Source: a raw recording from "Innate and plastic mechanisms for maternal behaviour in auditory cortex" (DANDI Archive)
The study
Mouse pups away from the nest emit ultrasonic distress calls, and virgin females can learn to retrieve them while co-housed with a mother and litter. The authors imaged excitatory or inhibitory neurons in the auditory cortex of females during tones, pup calls and altered calls, to ask how much of the sensitivity to calls is innate and how experience and oxytocin shape it.

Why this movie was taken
It is one of many recordings made at naive baseline, first retrieval and 24 h later; it was not chosen for what it shows. Mouse NV28 (C57BL/6), an initially naive co-housed virgin, was imaged in vivo 24 h after first retrieving. Inhibitory neurons carry a calcium indicator (type not recorded); a cell brightens as calcium rises with firing. Pitch-shifted versions of a pup call were played; the session name suggests call p26, listed as a prototype, with shifts of 3, 6 and 12 (probably semitones). Sound times are not stored. One grey panel; about 3.9 frames per second, 59.14 s, from raw frames 551-784 of 980. Running mean of 3 frames (0.8 s), 0.9 px smoothing, fixed contrast; no motion or bleaching correction. Scale not recorded; the picture may be rotated or mirrored.

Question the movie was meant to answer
Do inhibitory neurons change in brightness while pitch-shifted pup calls are played, and if so which cells, when and how strongly?

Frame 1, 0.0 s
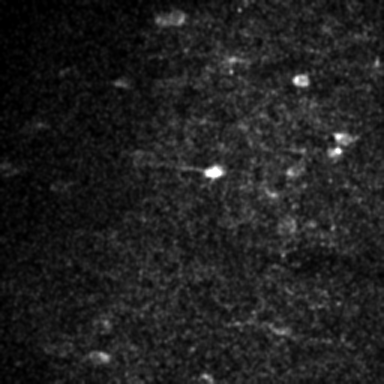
Inhibitory neurons of the auditory cortex, a sparse minority of cortical cells, release GABA onto excitatory cells and each other, and so set the strength, timing and selectivity of sound responses. When they fire, calcium enters through voltage-gated channels and binds the indicator; calcium typically rises quickly and takes up to a second or more to clear, so this movie can show bursts of firing but not single spikes. This female began retrieving pups a day earlier, and pitch-shifted calls test whether her inhibitory cells tolerate changes in a call's frequency or prefer the original.

At the start, only a scattered few cell bodies stand out from a faint mesh of neurites, as expected for a sparse labelled population. One central neuron is by far the brightest, its signal filling the soma and a long, thin process. Another shows a bright rim around a darker centre, probably indicator in the cytoplasm and excluded from the nucleus. Two bright somata lie almost touching, and several fainter cells are barely above background. One frame cannot separate recent firing from high resting calcium, strong indicator expression or better focus, so these brightnesses are only the baseline for judging later changes.

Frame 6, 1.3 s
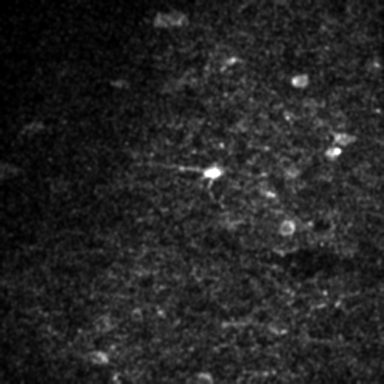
The tissue probably moved slightly through the imaging plane here, so most of these changes cannot be read as firing. From about 0.8 s a second, thin process comes into view on the central neuron, and a round cell deeper in the cluster sharpens into a rim around a dark nucleus. Other neurites fade at the same time. Fine processes appearing while others vanish fits a new optical slice better than calcium entry.

The best candidate for real activity is the lower of the two touching neurons. Its whole soma brightens by 0.3 s, stays bright to 0.8 s and is back near its starting level by 1.0 s, while its partner dims and stays dimmer. A brief burst in one cell would do this, but the sharp return is quick for calcium clearance. Because each image averages three frames, a single displaced frame could also produce it. Without sound times, neither can be tied to a call.

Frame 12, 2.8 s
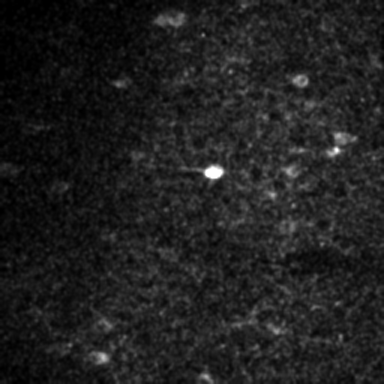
The imaged slice of cortex is probably still shifting in depth, so these brightness swings mostly report which part of each inhibitory neuron is in focus. The central neuron dims to a minimum at 2.0 s, then fills out into a bright, rounded soma by 2.8 s as its curved lower process disappears. Calcium entry could brighten the soma but would not erase its dendrite. Meanwhile the deeper round cell loses its rim, the upper cell changes from a lopsided bright body into a ring around a dark nucleus, and a faint soma emerges between the central neuron and the touching pair.

The lower touching neuron brightens again from 1.5 to 2.0 s and shrinks to a small bright patch by 2.8 s. Its peak coincides with the dimming of both its partner and the central cell, which weakens the earlier case for a burst: repeated movement now explains it better, though firing on top of that remains possible. No call response can be identified here.

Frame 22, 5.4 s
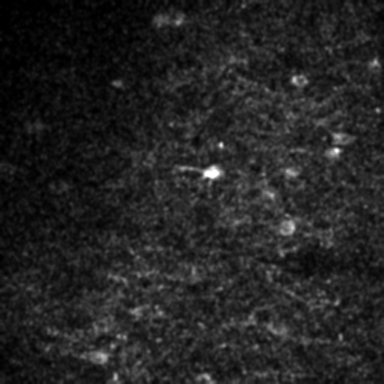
The cortex seems to hold fairly still until about 3.6 s, with the mesh of inhibitory neurites at its dimmest, and then changes gradually toward a state like the one near 1.3 s. During the steady stretch, no inhibitory neuron brightens clearly, so there is no sign of a strong call response, although a call may not have been playing.

From about 4.1 s the central neuron's soma shrinks and dims while its long process sharpens. The round cell in the cluster regains its rim around a darker nucleus, strongest at 5.4 s. Firing could raise calcium in that round cell, but its rim came and went with the same shift before, and the process low in the field fades, so refocusing explains it better. The neurite mesh meanwhile brightens by about a quarter. Shared calcium entry in neurites is possible, but so is a section richer in them.

A compact bright point near the central soma returns by 5.1 to 5.4 s, in the place where it was visible from 1.3 to 1.8 s. It is probably a neurite crossing the plane, though local calcium entry is possible.

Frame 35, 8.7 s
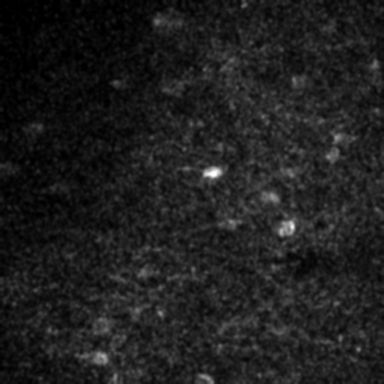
The imaged slice of cortex probably wobbles only modestly until about 8.2 s, then shifts faster to a different depth by 8.7 s. In that last half second, the upper ring-shaped cell and both touching neurons fade, the central neuron loses most of its processes, and an elongated body with a thin process comes into view beside the deeper round cell. A faint streak was already there at 8.2 s. Coordinated firing would not make dendrites vanish in one cell while revealing another cell's outline.

The touching pair trade brightness earlier: the lower cell leads around 6.4 s, the upper from 7.2 to 8.2 s. Refocusing probably explains this too.

The round cell is the exception worth following, since it grows somewhat brighter while most neighbours dim. Calcium entry is possible, but its even rim becomes patchy, so a new section through it is equally plausible. The bright point near the central soma lingers, fluctuating, until about 7.7 s and then fades, favouring a neurite crossing the plane over a brief calcium event.

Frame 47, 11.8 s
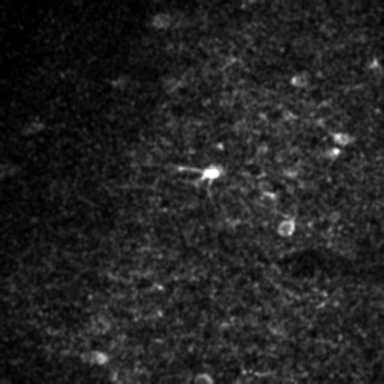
The cortex probably drifts back through focus here, ending near a slice seen earlier, but the central neuron may also be firing by the end. It is dim at 9.2 s, shows its curved lower process by 10.2 to 10.8 s, then brightens sharply from 11.3 to 11.8 s in the soma, long process and short dendrite stubs together. Calcium entry during a burst could light soma and proximal dendrites at once. Yet the upper touching neuron and the ring-shaped cell also sharpen at 11.8 s, and the elongated body beside the round cell fades, so refocusing must contribute. The bright point near the central soma also returns, supporting a neurite crossing that plane.

The round cell and lower touching neuron are both bright around 10.2 s while the central cell is still dim. Shared activity is possible, but the round cell's rim simply becomes even again, so its earlier rise looks less like firing.

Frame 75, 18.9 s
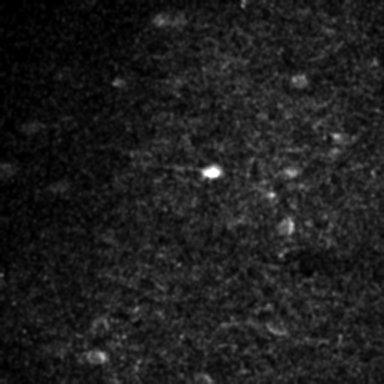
The central inhibitory neuron holds a high signal for several seconds, the best candidate so far for sustained firing, though a thicker section through its soma could look the same. The slice first shifts: a branched neurite beside the touching pair and several bright points are visible near 13.1 to 13.6 s, as the whole neurite mesh brightens briefly by about a quarter, and the branched neurite is gone by 14.1 s. From 15.4 to 17.7 s, the tissue looks steadier, and the central soma stays large and saturated with its long process in view. Repeated spiking could keep calcium high in this way, but saturation hides how much it varies.

The rise is partly shared. The ring-shaped cell is bright from about 13.5 to 16 s, the upper touching neuron from 14.3 to 17.4 s, and the lower one until about 15.5 s, after which it fades first; the round cell shows no such rise. Shared activity could do this, but so could one favourable depth that suits these somata.

By 18.9 s the touching pair and the ring-shaped cell have dimmed, while the central soma has shrunk and its process nearly vanished. That joint loss points to another depth shift rather than calcium clearance alone.

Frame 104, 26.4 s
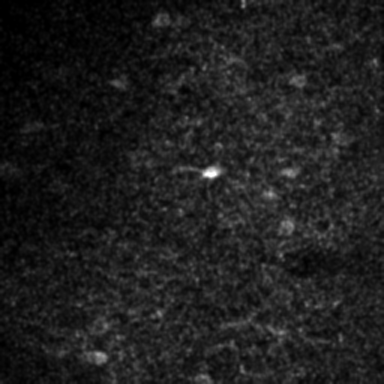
The central inhibitory neuron loses signal overall, but in a series of dips and recoveries rather than a smooth decline. Its soma is still saturated at 20.2 s, drops sharply at 22.8 to 23.3 s, brightens again at 24.0 to 24.6 s with its curved lower process back in view, dips near 25.3 s and recovers at about 26 s. Bursts with calcium clearance between them could produce such a sequence. However, each cycle lasts only about two seconds, the soma falls and refills within half a second, and its processes return with it, so rhythmic movement through the focal plane explains it at least as well. This leaves the case for sustained firing unproven.

The touching pair is still distinct at 20.2 to 21.5 s and almost lost from 22.5 s onward, while the deeper round cell's lopsided rim becomes more even by 25.1 s. These opposing changes again suggest slow tissue drift.

The ring-shaped cell fills and brightens from 19.7 to 20.2 s, then returns to a dim ring by 21.5 s. A small burst is possible, but its changing outline also fits refocusing. No shared response to a call is evident.

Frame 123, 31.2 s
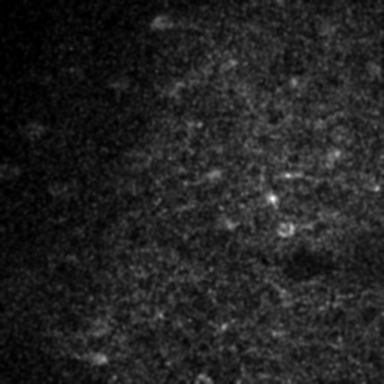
The imaged slice of cortex probably wobbles and then shifts deeper or shallower, carrying the central inhibitory neuron largely out of focus. Its soma dims at 27.1 s, recovers by 27.9 s, is bright again at 29.7 s, then fades at 30.5 s and is barely visible by 31.2 s. Calcium clearance could contribute to that last fall, but over the final step the ring-shaped cell shrinks to a small patch, the round cell shows a clearer rim around its nucleus, and the soma above it is replaced by a thin process. Such changes in outline point to a new section through several cells.

The small cell between the central neuron and the round cell is the best candidate for somatic firing: it brightens by 29.7 s and stays bright to 31.2 s while the central neuron fades. A burst could do this, but it also becomes more compact, so refocusing remains equally plausible.

In the last fraction of a second the whole mesh of neurites also begins to brighten, by about a quarter at 31.2 s. Because it rises across the field, calcium may be entering inhibitory neurites widely just after the tissue moves. Nothing here can be assigned to a call.

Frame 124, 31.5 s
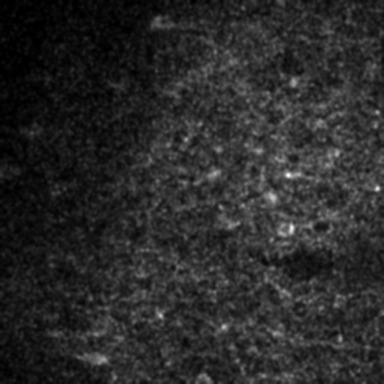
Inhibitory neurites across the whole field brighten together, most simply because calcium is entering dendrites and axons in a shared burst of activity. Within about 0.3 s the mesh gains another quarter, so it now stands some 50 to 60 per cent above its level half a second earlier. The rise extends from the cluster to tissue far from it, while the round cell stands no further above its surroundings than before. A stronger beam or detector would have brightened somata and mesh alike, and a small depth change would be unlikely to brighten every region at once.

The dark oval beside the round cell becomes distinct, and smaller holes open in the mesh. These are probably unlabelled cell bodies or small vessels, which stand out more when the neurites around them brighten, so they need not mean a new section.

Some displacement persists, however: the central neuron remains nearly out of view, the round cell's rim is uneven, and the small cell goes from a compact bright spot to a dimmer, broader patch. The tissue moved just before the mesh lit up, so a movement or startle by the animal may have driven both. A call could also have done so, but no sound time is available.

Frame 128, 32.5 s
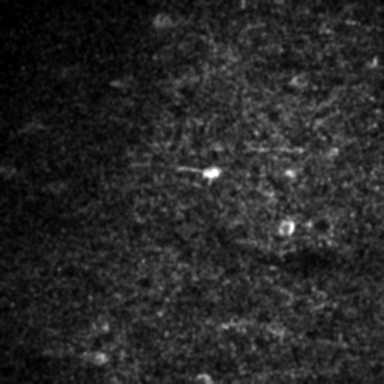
The shared calcium rise in the inhibitory neurites peaks at about 31.7 s, some 70 to 80 per cent above its earlier level, and then declines, leaving roughly half of the gain by 32.5 s. A rise in well under a second followed by a slower fall is what an indicator reports when many neurites fire together and calcium is then cleared. A long, thin neurite above the small cell and several other fine processes stand out from 32.0 s, as active dendrites would.

The central inhibitory neuron recovers as the mesh fades. Its soma begins to return at 32.0 s, strengthens by 32.3 s and is near saturation at 32.5 s, with its long process and a short dendrite stub reappearing. The round cell brightens over the same half second, and its uneven rim closes into a complete ring. Late firing in these two cells is possible, but the cortex is also settling back from its displacement, which would refocus both somata at once.

The small cell fades until it is barely distinct, either through calcium clearance or loss of focus. This is the first clearly shared activation in the movie, and without sound times it cannot be tied to a call rather than to the movement that preceded it.

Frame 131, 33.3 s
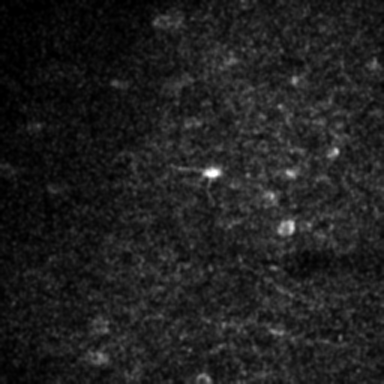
Calcium is clearing from the inhibitory neurites, and the mesh falls back to within about a tenth of its earlier level by 33.3 s, roughly a second and a half after its peak. The long neurite above the small cell breaks up and is nearly gone, and the dark oval beside the round cell blurs away as the tissue around it dims. Both fit a fading shared signal.

The central inhibitory neuron stays saturated while its short lower stub lengthens into the curved process seen before, and the round cell is brightest near 32.7 s and then eases slightly as its centre fills. These somata therefore peak about a second later than the mesh. Either they fired late, or the cortex is still settling into the slice it occupied before the displacement; the returning process favours some refocusing.

The small cell between the central neuron and the round cell returns as a diffuse body from 32.8 s, so its earlier fade now looks more like lost focus than calcium clearance. One cell just past the far end of the fading neurite brightens steadily while the mesh around it dims. A modest burst is possible, but it also becomes more compact, so refocusing fits equally well.

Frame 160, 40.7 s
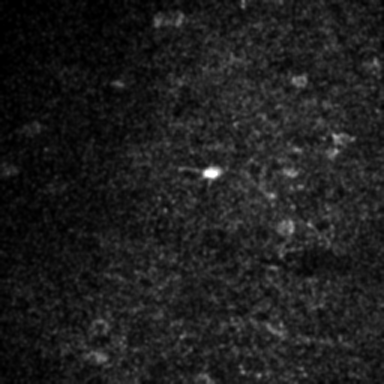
The best candidates for real firing here are the round cell and the lower touching neuron, which peak together at about 38.0 s and are weaker by 39.4 s. The round cell builds slowly from 34 s, climbs faster over the last second and loses most of that gain within a second, while its ring-shaped outline changes little. Both cells are brighter at the peak than at 33.3 s. A brief shared burst could add calcium in both. However, the same two cells also brightened together near 10.2 s while the central neuron was dim, and here the central neuron again dims as they peak, so a recurring depth may explain much of it.

The central inhibitory neuron dips at 36.6 to 36.9 s, recovers by 37.6 s, dips again at 38.4 to 38.6 s and is then saturated and steady from about 39 s. Renewed firing is possible, but these dips last only about half a second and the tissue is still shifting slightly: the ring-shaped cell regains its ring from 34.6 s, the upper touching neuron reappears by 35.8 s, and neurites beside the round cell come and go. Without sound times, none of this can be tied to a call.

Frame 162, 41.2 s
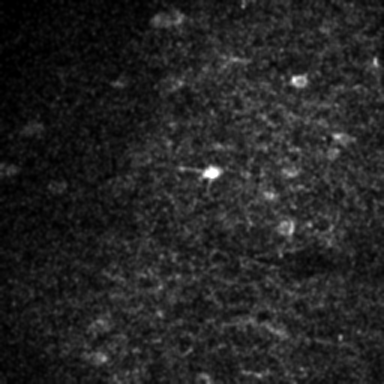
The ring-shaped inhibitory neuron is probably firing here. Its signal above the surrounding tissue almost doubles over half a second, climbing at each step while its outline stays nearly the same, and it ends as a bright rim around a dark nucleus. A burst would raise calcium in the cytoplasm this way, although the three-frame average could stretch a sudden change into a ramp.

The mesh of neurites brightens by about a fifth across the field at the same time, so the cell's rise is part of a modest shared increase. The dark oval beside the round cell becomes distinct as the neurites around it brighten, which does not require a new section. There is little sign of a depth shift large enough to explain the rise: the central, round and upper touching neurons and the body between them keep almost the same outlines, and the central neuron stays saturated with slightly clearer processes. Finer changes, such as an oblique neurite near the round cell shrinking to a point and the lower touching neuron turning more diffuse, leave room for a small one.

The other somata do not share a rise of this size, so any response is led by one cell. No sound time links it to a call.

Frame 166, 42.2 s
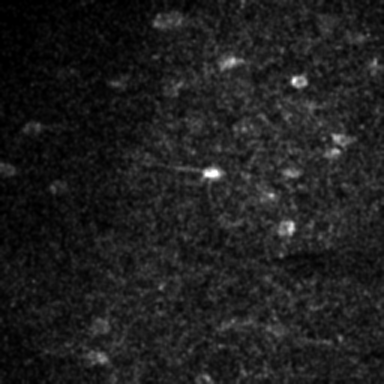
The ring-shaped inhibitory neuron reaches its peak at about 41.4 to 41.7 s and then starts to lose signal, keeping nearly the same outline. Calcium entering during a burst and beginning to clear would give exactly this order, so it remains the strongest somatic candidate in the movie so far, though a small change in focus cannot be excluded.

The shared rise in the neurite mesh is shorter: it peaks at 41.4 s and is gone by 42.2 s. As the mesh dims, the dark oval beside the round cell vanishes, and that cell's lopsided rim becomes a more compact, filled body. Brief activity across many neurites, outlasted by one soma, is the simplest reading.

Other changes still point to some refocusing. Near the ring-shaped cell, a thin neurite widens by 42.2 s into a bright, angular soma, which calcium alone would not do. The lower touching neuron regains a bright soma by 41.7 to 42.0 s as its partner fills out. The central neuron's lower process is sharp at 41.5 s and fades by 42.2 s as its soma shrinks and dims, where calcium clearance may contribute.

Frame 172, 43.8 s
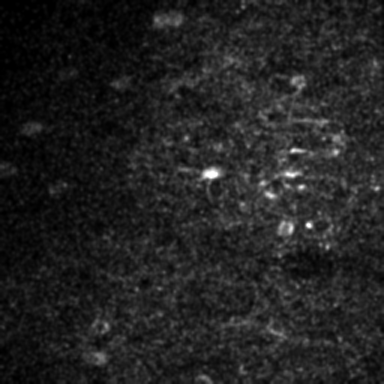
The cortex seems fairly steady until about 43.3 s, and the ring-shaped inhibitory neuron loses signal during that stretch while keeping its outline. About half of its gain is gone within a second of its peak near 41.5 s, a normal pace for calcium clearing after a burst, which strengthens that case. The angular soma nearby and, briefly, the central neuron also dim, so some slow defocus remains possible.

From 43.5 s inhibitory dendrites across the cluster light up, nearly doubling in brightness by 43.8 s, while the wider mesh rises by about a fifth. Thin processes, including one leading from the ring-shaped cell, a streak where the body between the central neuron and the touching pair lies, and a compact spot beside the dark oval all appear together. Shared calcium entry into dendrites is a good explanation, because the central, round and distant cells keep their places and outlines and the dark gaps would stand out only because neurites around them brighten. A depth shift probably adds to it, since the touching pair breaks up and the central neuron's curved process returns from about 43.3 s. Without sound times, this cannot be tied to a call.

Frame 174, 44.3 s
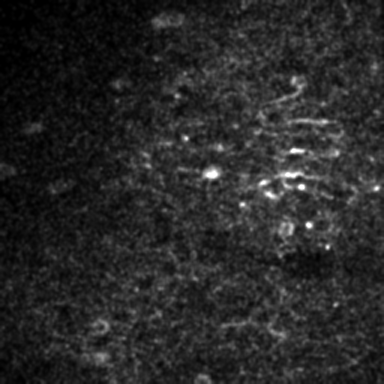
Calcium activity in the inhibitory dendrites reaches its height: the processes lit in the cluster now stand more than two and a half times above their level a second earlier, and the mesh across the field is up by about 40 per cent. The ring-shaped cell shows one dendrite clearly, a curved, oblique process that sharpens at its base by 44.0 s and stays sharp at 44.3 s. Nearby, a bright streak extends into a longer, uneven process, and several points brighten where neurites probably cross the plane. The distant cells and the round cell keep their outlines, and tissue far from the cluster brightens too, which fits a shared event better than a new slice alone.

Dendrites can carry calcium without much somatic signal, from local synaptic drive or backpropagating spikes, and no soma brightens convincingly here. Some change of section still seems likely: the straight process seen beneath the ring-shaped cell at 43.8 s fades as the oblique one appears, its soma becomes patchier and slightly dimmer, and the central neuron loses its curved process. The three-frame average may have briefly overlaid two depths. Whether a call, a movement or spontaneous activity drove this cannot be told.

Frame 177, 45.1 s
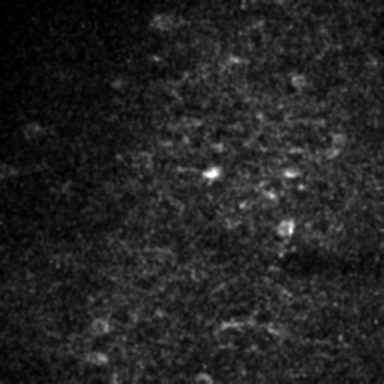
Calcium is probably clearing from the inhibitory dendrites. The lit processes lose about 70 per cent of their gain by 45.1 s, in under a second, and the wider mesh, which peaks slightly later at 44.5 s, loses about half of its own. The ring-shaped cell's curved process fades from its far end and is gone by 45.1 s, while its patchy soma rounds into a complete but dim ring. Straight neurites and bright points across the cluster weaken at each step, and the long streak nearest the small cell shrinks to a compact oval body. This graded decline, faster in bright thin processes than in the diffuse mesh, fits calcium clearance, which is usually quick in small dendrites.

Two faint bodies also re-form where the touching pair probably lies, so the section through those somata is changing as well. The round cell brightens with nearly the same outline while most neighbours fade, so a modest burst is possible, but the gain is strongest on the side facing the dark oval, whereas calcium should rise more evenly through the cytoplasm. The central neuron stays saturated and regains a short lower stub.

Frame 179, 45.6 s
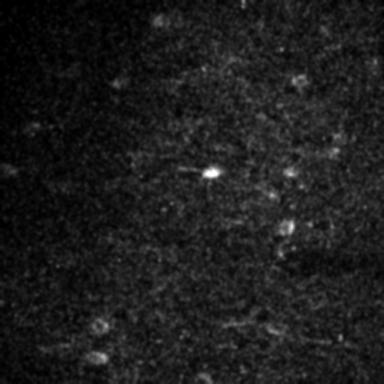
The shared dendritic signal has run its course, and inhibitory neurites return to their resting brightness by 45.6 s, about two seconds after they began to light up. The mesh around the central neuron thins at each step, the compact oval body and the small cell beneath it both dim, and a bright point beside the small cell is gone. Calcium clearance accounts for this joint decline well, and several cells in the cluster again look much as they did before the event. Meanwhile the central neuron stays saturated, losing its lower stub as its long process sharpens, a swap that clearance would not produce, so slight refocusing continues.

The round cell gives back its recent gain: its bright side dims by 45.3 s and a darker nucleus shows by 45.6 s. Calcium clearing after a modest burst is possible, and its fall together with its neighbours suits either shared activity or defocus.

Away from the cluster, an elongated soma fills out and brightens steadily. Firing could do this, but the neighbouring cell's nucleus becomes clearer at the same time, so refocusing is likelier. The event as a whole cannot be assigned to a call.

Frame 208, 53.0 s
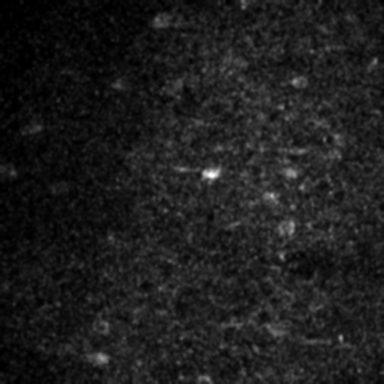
The inhibitory network is at its quietest over these seven seconds, with the neurite mesh near its lowest level and no strong shared activation, while the cortex probably wobbles around one depth. The central neuron dims at 48.1 s, recovers by 49.2 s, dims again to a low at 51.7 to 52.3 s and partly recovers by 53.0 s, its long process weakening and returning with the soma. Bouts of firing with calcium clearance between them could do this, but the small cell between it and the round cell sharpens to a compact point as the central neuron dims at 48.1 and 51.7 s, which suggests a recurring depth.

The round cell brightens at 48.1 s mainly on the side facing the dark oval, which sharpens too, then settles into a dimmer, more even ring. It brightens again, with the lower touching neuron, near 52.3 s, just as the central neuron is dimmest. The same trio behaved this way near 10 s and 38 s, so refocusing explains it better than a shared burst.

The touching pair, clear until 48.1 s, is nearly lost by 50.4 s. Calcium clearance may contribute, but a thin neurite beside it at 53.0 s points to a changed section. Without sound times, these changes cannot be tested against the calls.

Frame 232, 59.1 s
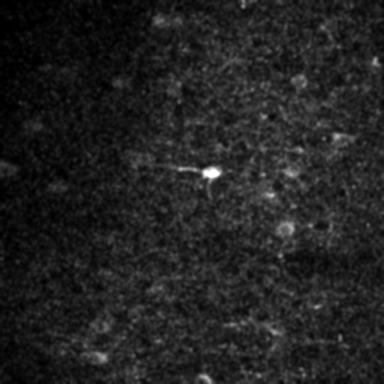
The central inhibitory neuron ends the movie with its strongest rise of this interval, and firing may contribute, but the cortex is probably moving through focus too. The neuron declines from 53.2 s to a low near 57.5 s, begins recovering by 58.1 s and is saturated at 59.1 s, with its long process bright and its curved lower process back. A burst could fill soma and proximal dendrites with calcium this quickly. Yet the dark oval beside the round cell sharpens, and a body with a short process emerges where the touching pair probably lies, so the section is changing as well.

From about 55.3 to 56.6 s the neurite mesh brightens by about a quarter across much of the field, and the small cell briefly becomes a compact bright point. A modest shared calcium rise is possible, with little matching change in the larger somata.

The round cell nearly fades at 56.1 s, returns lopsided by 58.1 s and closes into a ring at 59.1 s. Shared activity with the central neuron is possible, but refocusing explains the changing rim better.

The movie therefore ends with candidate activity but no demonstrable response to pitch-shifted calls; sound times and motion correction would be needed.

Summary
Inhibitory neurons restrain and time the auditory cortex's responses by releasing GABA. Firing lets calcium in and brightens the indicator, but so does bringing a soma into better focus. The clearest activity here is in their neurites. The mesh of dendrites and axons brightened across the whole field by some 70 to 80 per cent at 31.7 s, and by about 40 per cent around 44.4 s, when dendrites in the cluster stood out more than two and a half times brighter. Both events rose in about a second or less and faded in one to two, while most somata gained little. Smaller shared rises came near 1.3, 5.4, 13.3, 41.4 and 56 s. Among somata, the ring-shaped cell gave the best single transient, more than doubling from 40.7 to about 41.5 s and losing half of its gain within a second. The central neuron was brightest for most of the movie, saturated from 15.4 to 17.7 s, then swung up and down, nearly vanishing at 31.2 s and rising again by 59.1 s. The cortex also moved, most clearly near 9 and 31 s, so many single-cell changes probably reflect focus.

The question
Inhibitory neurons do change in brightness, but this movie does not show that pitch-shifted calls drive them. The strongest shared changes are the neurite rises at 31.7 and 44.4 s; the best somatic one is the ring-shaped cell's at 41.5 s. The central neuron at 11.8, 32.5 and 59.1 s, and the round cell with the lower touching neuron near 10, 38 and 52 s, are weaker candidates because they change as the focus does. Saturation hides the central neuron's true range. Sound times are missing, so nothing can be assigned to a particular shift. In pitch-shift recordings from this and another mouse, the neurite signal rises repeatedly about every 5.1 s, as expected if calls were played at that interval. Here the same test finds no reliable rise on that cycle, in the mesh or as a positive response in any soma, although the 44.4 s event would fall at the expected point of it.

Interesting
1. The 31.7 s neurite rise began just after the tissue moved, so a movement or startle may have driven it. In other work, sounds and spontaneous arousal both trigger small body twitches in mice, and auditory cortex responds differently in the two cases [PMC13326863]. I am confident of the rise and the displacement, not of the cause. Synchronised video, sound times and a calcium-independent reference marker would test this.

2. In the pitch-shift recordings from this and another mouse, the pattern of neurite rises repeats about every 30.7 s, six cycles of 5.1 s, as if six sounds came in a fixed order. Here 30.7 s is also the best-matching interval, but weakly. If so, particular shifts may drive these cells more than others. This is an inference from timing alone; the stimulus log would settle it.

3. The central neuron stays far brighter than its neighbours and often lacks the dark nucleus they show. It could fire tonically or express much more indicator; indicator filling the nucleus is a known sign of overexpression and disturbed calcium signalling [PMC5904127]. I am confident of the brightness but not the cause, since saturation could hide a nucleus. Lower-gain imaging, a depth stack and targeted recording would test this.

